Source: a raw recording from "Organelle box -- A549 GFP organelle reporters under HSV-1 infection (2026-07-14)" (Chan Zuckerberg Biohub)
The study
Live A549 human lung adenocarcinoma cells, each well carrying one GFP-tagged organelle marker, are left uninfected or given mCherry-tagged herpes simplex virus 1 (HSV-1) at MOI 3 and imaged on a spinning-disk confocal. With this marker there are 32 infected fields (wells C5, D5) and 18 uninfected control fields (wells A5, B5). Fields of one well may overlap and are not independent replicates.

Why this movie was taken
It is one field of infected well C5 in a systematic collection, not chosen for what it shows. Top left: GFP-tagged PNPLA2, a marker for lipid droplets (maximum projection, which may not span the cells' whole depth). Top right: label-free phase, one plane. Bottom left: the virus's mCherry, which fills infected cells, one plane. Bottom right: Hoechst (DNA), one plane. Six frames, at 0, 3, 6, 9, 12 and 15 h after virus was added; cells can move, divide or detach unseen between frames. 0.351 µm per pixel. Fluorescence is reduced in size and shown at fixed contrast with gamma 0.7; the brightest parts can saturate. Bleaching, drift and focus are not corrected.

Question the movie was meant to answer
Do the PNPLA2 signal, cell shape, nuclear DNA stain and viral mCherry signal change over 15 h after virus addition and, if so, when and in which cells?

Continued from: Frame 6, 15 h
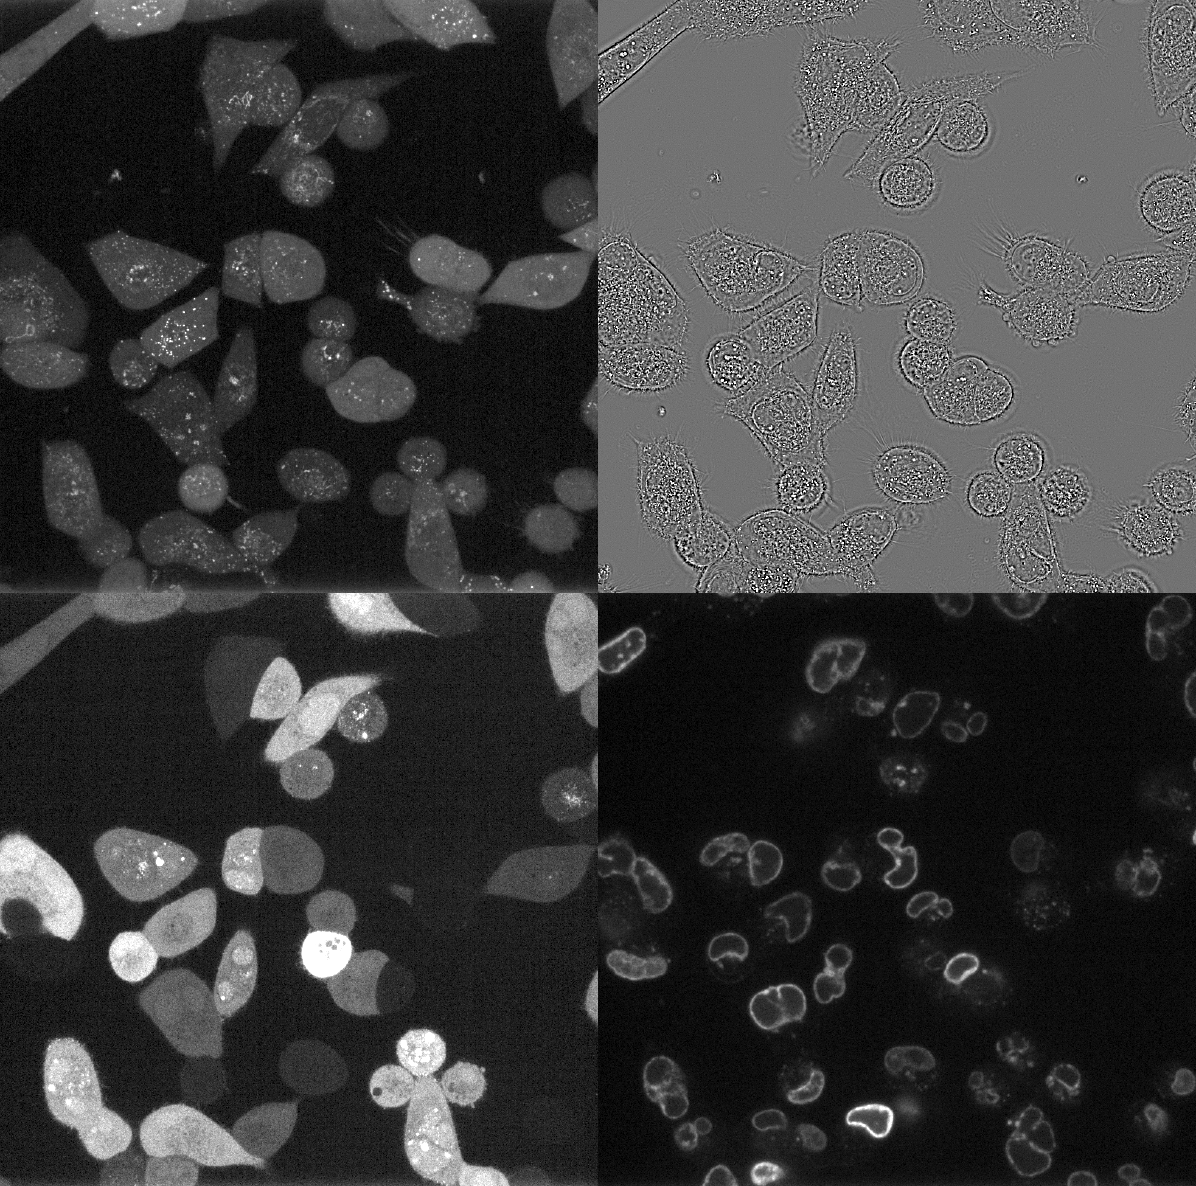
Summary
HSV-1 gradually took over most of this field, cell by cell. PNPLA2 works on lipid droplets and also shows as a diffuse pool. Both were present at 0 h in spread cells without detectable reporter. By 3 h some cells had rounded, and by 6 h the sheet had opened widely while only about seven cells made mCherry, most of them faintly. About fifteen were clearly positive by 9 h and most by 12 h, with brightening and late recruits through 15 h. Cell-covered area fell from about 77% to 37% of the field while nuclei barely declined in number, so cells contracted rather than detached en masse. Two other infected fields also contracted, whereas three uninfected fields spread and kept dividing. From 9 h, many positive cells had DNA pressed into a rim around a dark interior, and by 12 h two cells had made this change with only faint mCherry. Expanding replication compartments probably displaced the chromatin, as in other cells [PMC6832731], though nothing here labels them. Some cells rounded and later re-spread, so contraction was not simply death. The staggered onset probably combines unequal virus dose, unequal pace (known to differ by more than 3 h between cells [PMC5671993]) and perhaps secondary spread. PNPLA2 puncta persisted throughout but became fewer.

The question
Largely answered for three readouts. Viral mCherry clearly rises: absent at 0 h, at most a trace in one cell at 3 h, in a minority at 6 h, in most cells by 12 h, and brighter at 15 h; uninfected fields show no comparable rise. Nuclear DNA changes clearly in many positive cells from 9 h, while several negative cells stay textured. At 6 h rim-bright nuclei already exceed those in uninfected fields, even among mCherry-negative cells; at 3 h they do not. Cell shape changes from 3 h, before clear reporter and also in negative cells. Because uninfected cells stay spread, this goes with virus exposure, but with only two wells per condition compared and no infection marker earlier than mCherry, whether each retracted cell was infected is unresolved. PNPLA2 is unresolved. Bright puncta per nucleus about halve between 3 and 6 h, faster than in uninfected fields, but rounding merges puncta in projection. By 15 h uninfected fields have lost about two-thirds as well, so bleaching or culture conditions explain much of the decline.

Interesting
1. Reporter brightness, nuclear remodelling and shape are only loosely coupled. A dim cell touching the spindle cell has a large, strongly rimmed double-lobed nucleus at 9–15 h, and a sharply retracted cell becomes faintly positive only at 15 h. Replication and adhesion loss may progress independently of reporter accumulation, or mCherry may vary with cell thickness. Moderate confidence; test with ICP8 staining, viral-genome labelling and z-stacks.

2. mCherry becomes enriched over nuclei, clearly by 12 h in the spindle cell and by 15 h in a long cell, and foci that fill one rimmed nucleus at 9 h later lie mostly beside it. Tagged protein may enter nuclei and mark viral structures that then leave, or the reporter may aggregate. The enrichment is fairly clear, its meaning uncertain. Test by identifying the fusion, co-staining capsid and nuclear envelope, and imaging faster.

3. PNPLA2 changes between puncta, perinuclear networks and compact clusters, notably in the spindle cell at 9–12 h. Uninfected cells and a reporter-negative cell at 3 h also show perinuclear PNPLA2 networks, probably lipase on ER-like membranes, so a viral cause has low confidence. The faster puncta decline at 3–6 h deserves testing with neutral-lipid dye, an ER marker, full-depth stacks and single-cell tracking in infected and control wells.

